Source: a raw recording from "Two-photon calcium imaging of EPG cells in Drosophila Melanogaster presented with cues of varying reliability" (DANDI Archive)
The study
Head-fixed Drosophila walk on an air-supported ball during two-photon imaging of EPG (head-direction) neurons, with a visual stripe and/or wind as direction cues. It asks how cue reliability shapes the head-direction signal and how cues are combined and learned.

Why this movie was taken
It is one of many recordings, not chosen for what it shows. Adult female, fly 28, 60D05/GCaMP7f (brighter when calcium rises). The protocerebral bridge runs across the frame; each half maps the full circle of directions. A bright stripe is in closed loop: normal gain until 19.8 s, then inverted gain (stripe moves the wrong way when the fly turns). Ball heading, cumulative: between about -80 and +115 degrees for most of the first 36 s (lowest -91 at 28.5 s), then mostly turning one way, from -77 at 33 s to 595 at 57 s. Top: fluorescence, mean of 12 planes. Bottom: rise above each pixel's 20th percentile, which also shows leftover brain movement. 183 frames, 0 to 59.46 s, 3 volumes averaged per frame; rigid motion correction, smoothing. No scale; stripe and fly are not visible; view may be mirrored.

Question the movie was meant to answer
Where along the bridge is EPG activity over time, and how does it relate to the fly's turning before and after the gain switch?

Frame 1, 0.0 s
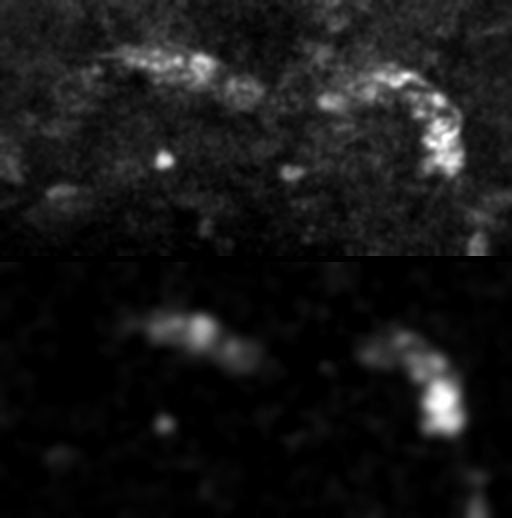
EPG neurons are the fly's compass cells. Each has its dendrites in one wedge of the ring-shaped ellipsoid body and sends its axon to one glomerulus of the protocerebral bridge, the structure filmed here. Known work holds that local excitation and broad inhibition keep one bump of activity on the ring, which appears once in each half of the bridge. PEN neurons push the bump as the fly turns, while visual ring neurons anchor it to the scene through plastic inhibitory synapses. Inverting the stripe's gain will set these two inputs against each other, testing which one the compass follows and whether it relearns the stripe.

At the start, with gain still normal, the EPG population already holds two calcium peaks: a strong one in the outermost glomeruli of one half, with a weaker tail along the arch, and a dimmer, broader one in the middle-to-inner part of the other. This offset fits a map repeated in the same order across the bridge rather than mirrored at the midline, as other work reports (PMC5440168). A glomerulus near the midline of the brighter half, about the third from it, glows in raw fluorescence but barely rises above its baseline, so it is probably not part of the bump at this moment. The isolated spots below the bridge are probably somata or neurites. One frame cannot relate bump position to heading.

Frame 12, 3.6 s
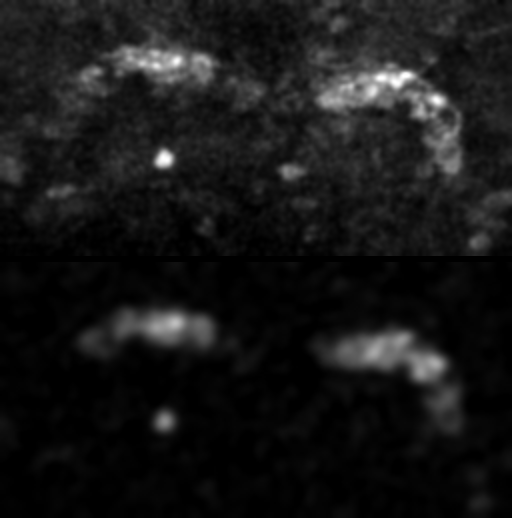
The EPG bump is moving around the compass as the fly turns. For about 2 s it only wavered by less than a glomerulus and returned. Then, between 2.3 and 3.6 s, calcium fell in the outermost glomeruli of the brighter half and rose in those nearer the midline. In the other half, activity moved from the inner glomeruli outward. Both peaks thus shifted the same way across the bridge, which supports the repeated, unmirrored map proposed earlier.

Partway through, the old and new positions were lit together, and a weak outer tail remains. Slow GCaMP decay and volume averaging could explain this, so it need not mean two competing bumps. The peaks are now broader and dimmer at their brightest point, probably for the same reason.

The ball heading rose by 65 degrees in the first 3.0 s, and the bump moved by nearly the same angle by 3.6 s. Inward movement in the brighter half therefore goes with positive turning under normal gain. PEN input probably drives the shift, but the stripe should push the bump the same way now, so this move cannot separate the two cues.

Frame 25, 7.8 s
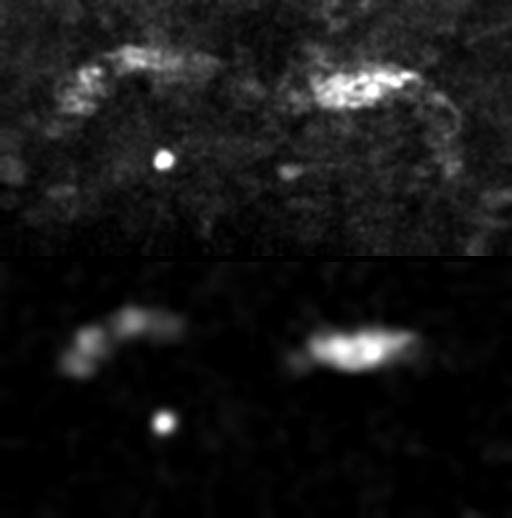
The EPG bump keeps moving around the compass, but with a reversal, because the fly turns, turns back and turns again. By 4.9 s, activity had shifted toward the midline in the brighter half and outward in the other. By 5.9 s it had stepped back by about a glomerulus, and from 6.5 to 7.8 s it moved on again, slightly past its earlier position. Both halves reversed together, as expected if they share one heading estimate from the ring. The heading did the same: 96 degrees at 4.5 s, 26 at 6.0 s and 65 at 7.5 s. PEN input and the stripe probably moved the bump together. The bump stepped back only about half as far as the fly turned, so its offset from heading has drifted by about 50 degrees.

The outer tail in the brighter half has gone, supporting residual calcium rather than a second bump. That half now holds a compact, bright peak; the other remains dimmer and spread over several glomeruli, so the two are not equal copies.

The brightest isolated spot below the bridge brightens gradually, without following the reversal, while its neighbour stays steady. It is possibly an EPG soma whose calcium integrates slowly, though local focus drift remains possible.

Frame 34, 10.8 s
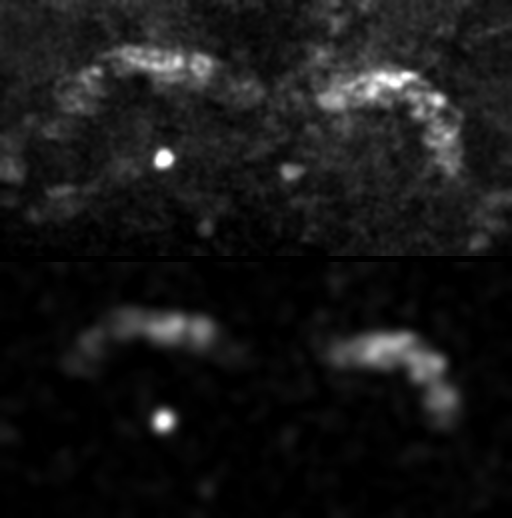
The EPG bump now moves back around the compass, towards where it started, because the fly turns the other way: heading falls from 65 degrees at 7.5 s to -18 at 9.0 s and is -10 at 10.5 s. In the brighter half, the next glomerulus outward joins by 8.5 s and the outermost ones by 9.1 to 9.8 s, while the inner edge dims. In the other half, calcium falls in the outer glomeruli and rises towards the midline. Both peaks thus retrace the earlier path together, as a single heading estimate on a repeated map predicts, and outward movement in the brighter half again goes with negative turning. A brief step back appears in both halves at 10.5 s and is undone by 10.8 s.

The brighter half's peak is now dimmer and spread over more glomeruli, but its middle has stayed lit for 3 s. Slow GCaMP decay alone would hardly last that long, so EPG neurons there are probably still firing, with the bump wide or wavering. The bright spot below the bridge stays almost steady through this reversal, which shifts the bump by only one to two glomeruli. If it is an EPG soma, its calcium is too slow or its tuning too broad to follow so small a move.

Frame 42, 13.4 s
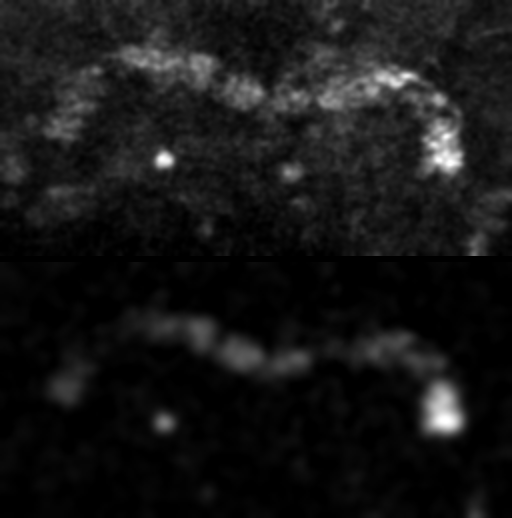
The EPG bump loses its compact shape for about 2 s, then forms again near where it began. At 11.1 s calcium still shifts outward in the brighter half. By 11.4 s, abruptly, its peak has dimmed, while glomeruli near the midline there and outer ones in the other half have risen. This pairing is what a repeated map predicts as activity wraps past the end. Until 13.1 s much of the bridge stays dimly lit, and at 13.4 s the outermost glomeruli of the brighter half rise sharply, with a weaker rise in the other half's inner ones.

Net turning does not explain this. Heading fell only 34 degrees between 10.5 and 12.0 s and then rose 81 by 13.5 s, whereas the bump re-formed more than a third of the ring from its position at 10.5 s, on the side linked to negative turns. The attractor therefore probably weakened, before local excitation and broad inhibition restored one peak at a new offset from heading. That offset lies closer to the one at the start, so the stripe may have pulled the compass back into register through ring-neuron input. Back-and-forth turning between the heading samples could add blur.

The bright spot below dims and stays dim after the bump re-forms, as a slow, heading-tuned cell would if the bump had left its preferred range.

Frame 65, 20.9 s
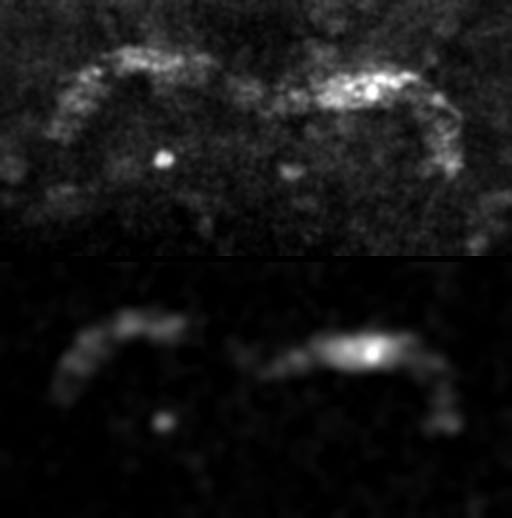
The EPG compass holds one heading for about 6 s, then swings quickly as the fly turns around the gain switch. By 16.0 s the dim activity along the bridge has cleared, leaving two peaks: the outer glomeruli of the brighter half and the middle-to-inner ones of the other. This is the attractor settled on one bump while the heading stays between 17 and 45 degrees.

Both peaks dim at 17.0 s and recover in place by 18.3 s. Slower walking could lower EPG activity without moving the bump, though a focus shift could also do this.

Between 19.6 and 20.9 s, activity moves about three glomeruli, toward the midline in the brighter half and outward in the other, leaving weak residual calcium behind. The first clear shift comes at 19.9 s, beside the switch at 19.8 s; the slight spread before it is no larger than earlier wavering. The fly was turning: heading rises from 32 degrees at 19.5 s to 114 at 21.0 s. Under normal gain, positive turns moved the bump this way, whereas the inverted stripe should now pull it the other way. This move therefore fits self-motion, probably carried by PEN neurons, leading the compass.

The bright spot fades during the hold and recovers with the shift, so it may be heading-tuned.

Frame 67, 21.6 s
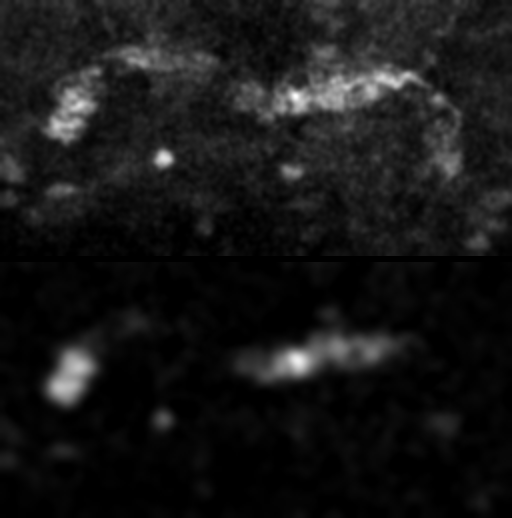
The EPG bump makes another fast step in the same direction, then nearly stops. Between 20.9 and 21.2 s, the brightest activity in one half jumps about two glomeruli toward the midline. In the other half, calcium falls along the inner arch and rises sharply in the outermost glomeruli. By 21.6 s these positions hold, while the trailing glomeruli and the old outer tail dim, as expected of residual GCaMP signal after the bump has moved on.

The outer peak is now compact and nearly as bright as its partner, so my "brighter half" label depends partly on which glomeruli are active.

The direction is still the one tied to positive turning under normal gain, and opposite to the inverted stripe's expected pull, so PEN-driven self-motion remains the likelier cause. Since 19.6 s, however, the bump has moved about 190 degrees, more than twice the 82 degrees the heading gained by 21.0 s. The fly may have turned further between heading samples, or the compass overshot the turn as its two inputs came into conflict.

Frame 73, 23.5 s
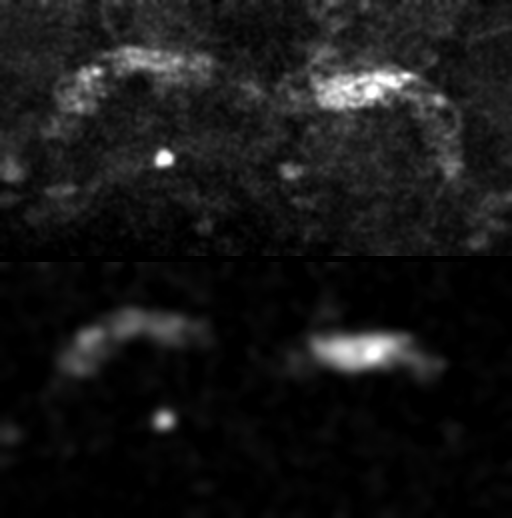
The EPG bump reverses, undoing roughly the fast step it made just before, because the fly turns back: heading falls from 114 degrees at 21.0 s to 42 at 22.5 s. Between 21.6 and 22.2 s, peak calcium in the brighter half moves outward from a glomerulus near the midline, while activity in the other half spreads from the outermost glomeruli onto the arch. The move then slows. By 23.5 s the trailing glomeruli have nearly faded, and the leading edge has crept further in both halves, so the repeated map holds after the gain switch.

The bump moves back by nearly 90 degrees, in the direction that negative turns drove it under normal gain. An inverted stripe in control would have moved it the other way, so the compass again appears to follow self-motion, probably through PEN cells.

The compact, bright peak and its dim, spread partner resemble the pattern at 7.8 s, so this asymmetry probably depends on which glomeruli are active. The bright spot below rises steadily while its neighbour does not, strengthening the case for a heading-tuned EPG soma or neurite.

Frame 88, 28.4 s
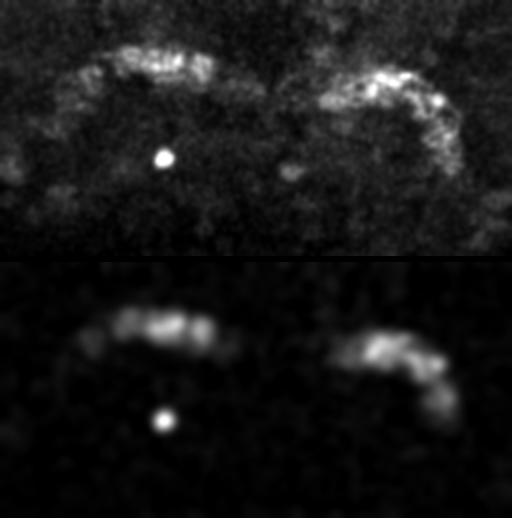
The EPG bump holds for about 2 s, then drifts slowly onward in the direction of its last reversal as the fly keeps turning negatively. Until 24.8 s both peaks only waver. From 25.2 s calcium creeps along the brighter half, reaching the outer glomeruli by 26.8 to 28.4 s as the inner edge dims. In the other half, outer glomeruli fade while those toward the midline brighten. The shift is about one to two glomeruli with no jump, and the halves are now almost equally bright, again suggesting that their asymmetry depends on bump position.

Heading falls from 37 degrees at 24.0 s to -91 at 28.5 s, its lowest. Outward movement in the brighter half with negative turning is the same pairing as under normal gain, so self-motion still sets the direction. The bump covers only about half the angle turned, however. The stripe's opposing pull may be holding it back, or path integration may simply run at low gain here.

The bright spot keeps rising gradually while the bump stays near the positions where the spot was bright before 11 s. It faded when the bump sat further out, so heading tuning with slow calcium is plausible.

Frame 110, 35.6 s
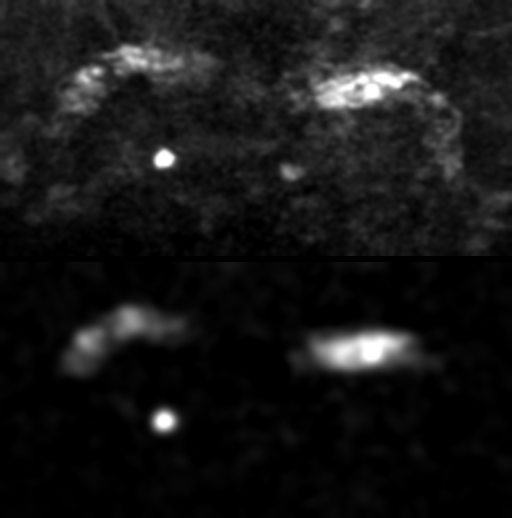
The EPG bump rocks back and forth with the fly's reversing turns, then holds. From 28.4 to 29.4 s calcium shifts toward the midline in the brighter half and outward in the other, and stays there until 31.4 s. It then moves back, furthest at about 32.5 s, when the brighter half's outer glomeruli light up. From 32.7 to 33.3 s it swings inward again by about a glomerulus, holds for 2 s, and starts to creep on at 35.6 s.

The heading shows the same sequence: -91 degrees at 28.5 s, about -50 at 30 to 31.5 s, -77 at 33.0 s and -42 at 34.5 s. Inward movement in the brighter half thus goes with positive turning under inverted gain, as it did under normal gain. A compass led by the stripe would have reversed this pairing, so PEN-borne self-motion probably leads.

The brighter half is again compact and its partner dim and spread, as at 7.8 and 23.5 s, supporting position-dependent asymmetry. The bright spot stays nearly steady throughout, but the bump moves little, so this says little about its tuning.

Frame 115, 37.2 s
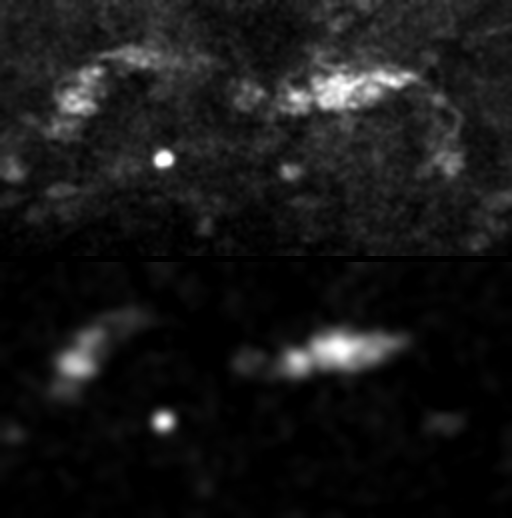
The EPG bump moves smoothly on in the same direction, because the fly is now in its long positive turn: heading rises from -42 degrees at 34.5 s to 46 at 36.0 s and keeps climbing. In the brighter half, the peak passes to the next glomerulus toward the midline, which brightens steadily from 35.9 s as the trailing edge fades. In the other half, activity leaves the arch for the outer glomeruli. The shift is about one glomerulus in 1.6 s, without a jump or reversal.

That is about 33 degrees per second, of the same order as the fly's turning. Inward movement again goes with positive turning, as it did under normal gain, whereas the inverted stripe should pull the bump the other way. The bump therefore appears to follow self-motion.

By 37.2 s, a glomerulus near the midline and the outermost one of the brighter half glow weakly. These probably mark the bump beginning to wrap past the end of each map, rather than a second bump. The bright spot below hardly changes while the bump moves only one glomerulus, so its tuning is not tested here.

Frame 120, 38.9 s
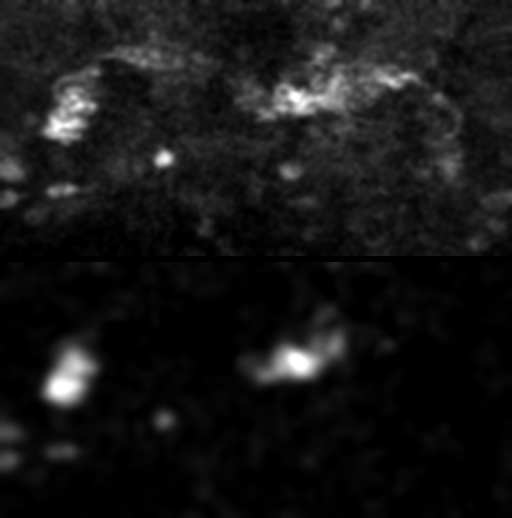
The EPG bump advances about one more glomerulus in the same direction as the fly's long positive turn continues, with heading rising from 88 degrees at 37.5 s to 162 at 39.0 s. Calcium passes between neighbouring glomeruli: both are lit at 37.9 s, then at 38.2 s the one nearer the midline in the brighter half and the outermost one in the other half take over together. By 38.9 s the trailing glomeruli have faded, leaving two compact peaks of similar brightness. The bump moves about 45 degrees, less than the fly turns, but in the direction set by self-motion rather than by the inverted stripe.

The outermost glomerulus of the brighter half brightens until about 37.9 s, then fades even as the bump advances, so my earlier reading of it as the start of wrapping is doubtful; brief weak activity or brain movement may explain it.

The bright spot below dims steadily while other spots beside the opposite half brighten. These could be EPG somata or neurites with different heading tuning, but a focus shift could produce the same exchange.

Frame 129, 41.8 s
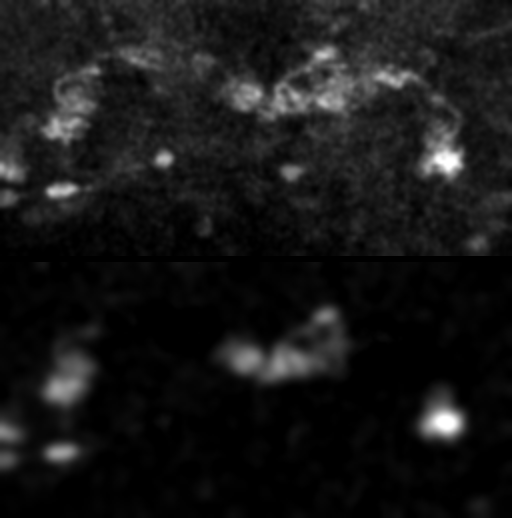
The EPG bump pauses for 1 to 2 s, then wraps around the end of its map, because the fly stops and resumes its positive turn: heading is 162 degrees at both 39.0 and 40.5 s, and 325 by 42.0 s. Until 39.9 s both peaks hold. At 40.5 s the peak beside the midline widens and the outermost glomerulus of the brighter half begins to glow. From 41.2 to 41.8 s that outermost glomerulus becomes the brightest, as a glomerulus next to the midline rises and the old peaks in both halves fade. If this midline glomerulus is the other half's innermost, the pair is what a repeated map predicts: opposite ends of each half are neighbours on the ring, so this is one continuous step, not a second bump.

The old positions remain lit, probably through GCaMP decay and a broad bump. The weak outer glow near 37.9 s may have been an early, abortive spread toward this step. The wrap goes the way positive turns drove the bump under normal gain, again as expected if PEN-borne self-motion leads and the inverted stripe does not.

The spots beside the opposite half keep brightening as the bright one fades, compatible with different heading tuning or a focus shift.

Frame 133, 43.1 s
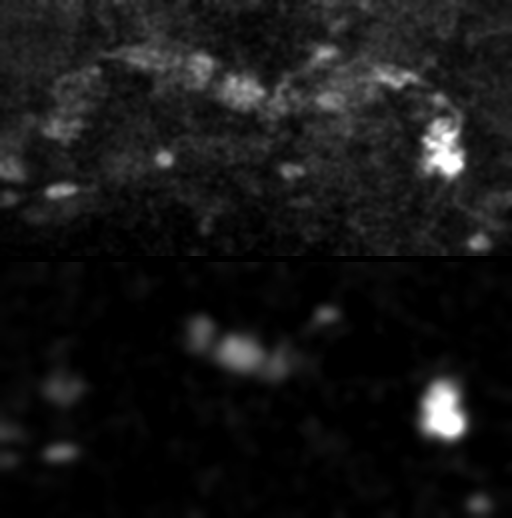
The EPG bump completes its wrap and begins to move along the map from the other end, as the fly ends a fast positive turn at a heading near 320 degrees. In the brighter half, the glomerulus next to the outermost one lights up mainly between 41.8 and 42.1 s, then both stay strong. In the other half, the innermost glomerulus stays lit and the next one outward becomes clear by 43.1 s after an early flicker. The old peaks beside the midline and in the opposite outer glomeruli fade over the same second, as expected if inhibition silences them and GCaMP then decays. This supports assigning that midline glomerulus to the other half, and one bump crossing the end of a repeated map. The fly turned 163 degrees between 40.5 and 42.0 s, while the bump has moved only about 90 since 40.5 s, so the compass follows the direction of the turn but undershoots its size.

The spots beside the opposite half now fade with the outer glomeruli there, while one below the brighter half's outer end brightens. This favours heading-tuned EPG somata or neurites, though local focus change remains possible.

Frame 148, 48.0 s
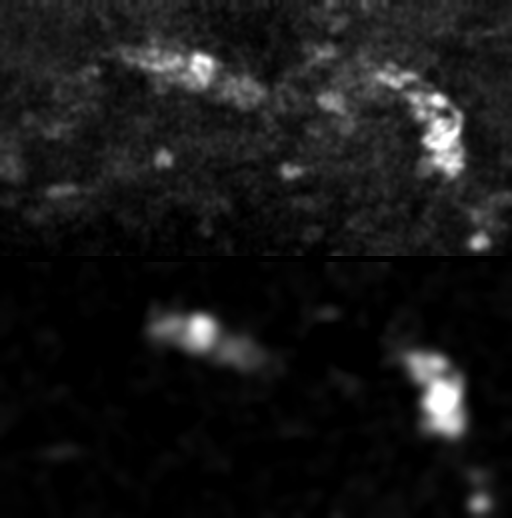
The EPG bump almost stalls near the end of its map for about 3 s, then steps on in the direction linked to positive turning. By 43.8 to 44.8 s it has even slipped back slightly: in the dimmer half calcium falls in the leading glomerulus and persists toward the midline, while the brighter half's peak settles in its outermost glomerulus. From 45.7 s the leading edges recover, and a weak glow appears ahead in the brighter half. After a slight fallback at 47.0 s, both peaks shift together by about one glomerulus by 48.0 s as the trailing ones dim.

The stall has a simple cause: the fly had almost stopped turning. Heading slips from 325 degrees at 42.0 s to 312 at 43.5 s, climbs to 350 by 46.5 s and then to 404 by 48.0 s, and the bump's slip, slow creep and step follow this order. It need not mean that conflicting cues held the compass back, although the bump again moves less than the fly.

The spots beside the opposite half fade almost completely after the outer glomeruli there go quiet, while the one below the brighter half's outer end strengthens, further favouring heading-tuned EPG somata or neurites.

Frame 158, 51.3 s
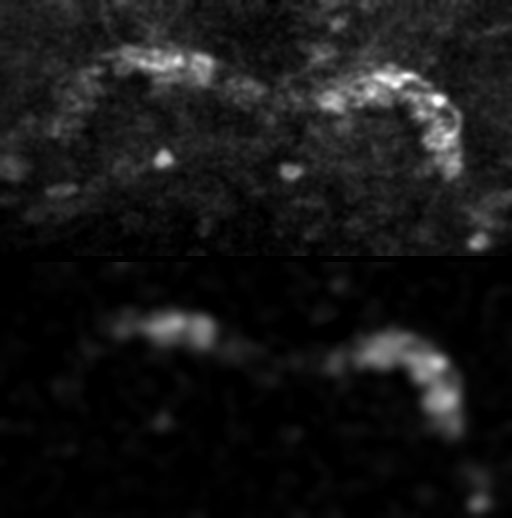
The EPG bump resumes its advance in the direction linked to positive turning, after holding for another second. Between 49.0 and 49.7 s, calcium drops in the outermost glomeruli of the brighter half and spreads over the arch, while the next glomerulus outward in the other half rises towards its neighbour. Both halves then nearly pause until 50.6 s. By 51.3 s activity reaches further inward in one half and outward in the other. The fly is turning slowly, from 404 degrees at 48.0 s to 457 at 51.0 s.

The bump is now dimmer and spread over several glomeruli per half. A fast turn just starting, blurred by GCaMP decay, could cause this, or conflicting PEN and stripe inputs may be loosening the attractor.

The bump has completed a little under one circuit since 33 s, whereas the fly has turned about 1.5. The compass has thus followed the sign of turning but undershot its size. An opposing pull from the inverted stripe could do this, as could a low gain of path integration.

The bright spot below brightens slightly again as the arch activates, as it did at earlier similar bump positions, so heading tuning regains some support.

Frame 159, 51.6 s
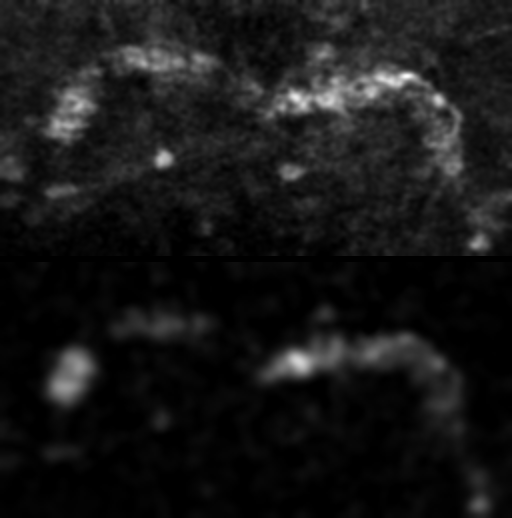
The EPG bump swings rapidly in the direction linked to positive turning, the fastest shift since the long turn began. In about 0.3 s, it moves more than three glomeruli: toward the midline in the brighter half, and from the arch to the outermost glomeruli in the other. At about 45 degrees per glomerulus, that is more than 400 degrees per second.

The glomeruli between old and new peaks rise or stay lit in the brighter half, favouring a sweep over a jump, although the other half shows a gap. The dim trail is probably residual GCaMP signal. The broad bump at 51.3 s was therefore more likely motion blur than a loosened attractor.

A body turn driving PEN cells may have started the sweep, but the fly turned only slowly up to 51.0 s and the move is larger than any turn yet recorded over 0.3 s could explain. An inverted stripe should pull the other way during a positive turn. The sweep makes good most of the distance by which the bump had lagged the fly, as if the compass were partly resetting.

A spot beside the opposite half faintly reappears as the outer glomeruli there activate, again suggesting heading tuning.

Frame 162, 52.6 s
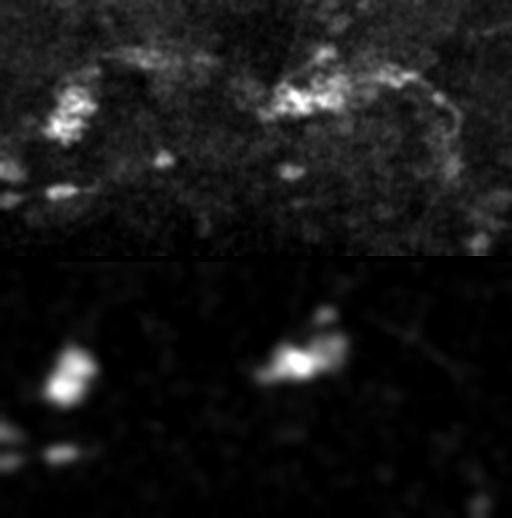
The EPG bump stops after its fast swing and sharpens in place, probably because the fly's turn has ended. By 51.9 s the dim trail along both arches has mostly faded, while the peaks near the midline of the brighter half and in the outermost glomeruli of the other have strengthened. To 52.6 s they barely move, with the bridge between them nearly dark. Renewed firing at one heading, with broad inhibition silencing other EPG neurons, would restore this compact shape, and it argues against a lasting weakening of the attractor by the cue conflict.

Heading reaches 541 degrees at 52.5 s, a gain of 84 since 51.0 s, whereas the bump has moved about 200. The compass therefore overshot this turn, after lagging the fly since 33 s. A correction of its offset, rather than turning alone, probably added to the swing.

The trail clears within about 0.7 s, so the longer dim activity around 12 s probably needed continued firing or movement, not GCaMP decay alone.

The spots beside the opposite half keep brightening after its glomeruli have levelled off, and the one below the brighter half's outer end dims. Delayed calcium in heading-tuned EPG somata or neurites could explain this, though focus drift remains possible.

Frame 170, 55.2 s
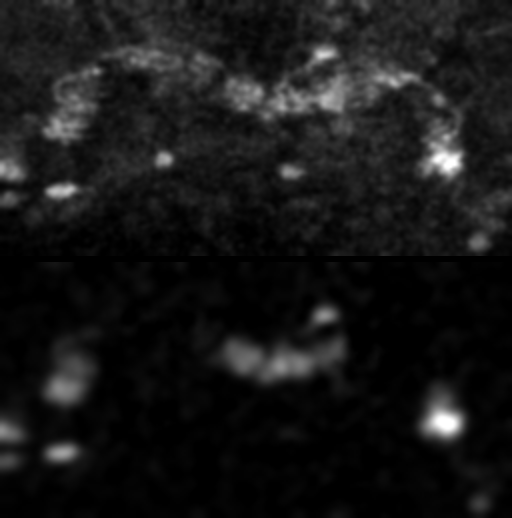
The EPG bump holds for about 1.6 s, then wraps past the end of its map a second time, because the fly pauses and resumes its positive turn: heading is 541 degrees at 52.5 s, 510 at 54.0 s and climbing towards 585 by 55.5 s. Both main peaks stay in place until 54.2 s, apart from a weak false start near 53.3 s, when the brighter half's outermost glomerulus lights up briefly and fades. By 54.9 s that glomerulus has lit up strongly, together with the other half's innermost, while the old peaks dim in both halves. The outermost one is brightest by 55.2 s. These are the same pairs as at 41.2 to 41.8 s, so a repeated map predicts one step on the ring. The old positions still glow, as slow GCaMP decay or a broad bump would allow.

The two wraps enclose one circuit of the bump, during which the fly turned only about 265 to 285 degrees. The extra came from the sweep near 51.5 s, which exceeded the turn. The compass therefore follows the sign of turning, as under normal gain, but not at a steady gain.

The spots beside the opposite half stay bright as its outer glomeruli fade, fitting slower calcium in EPG somata or neurites.

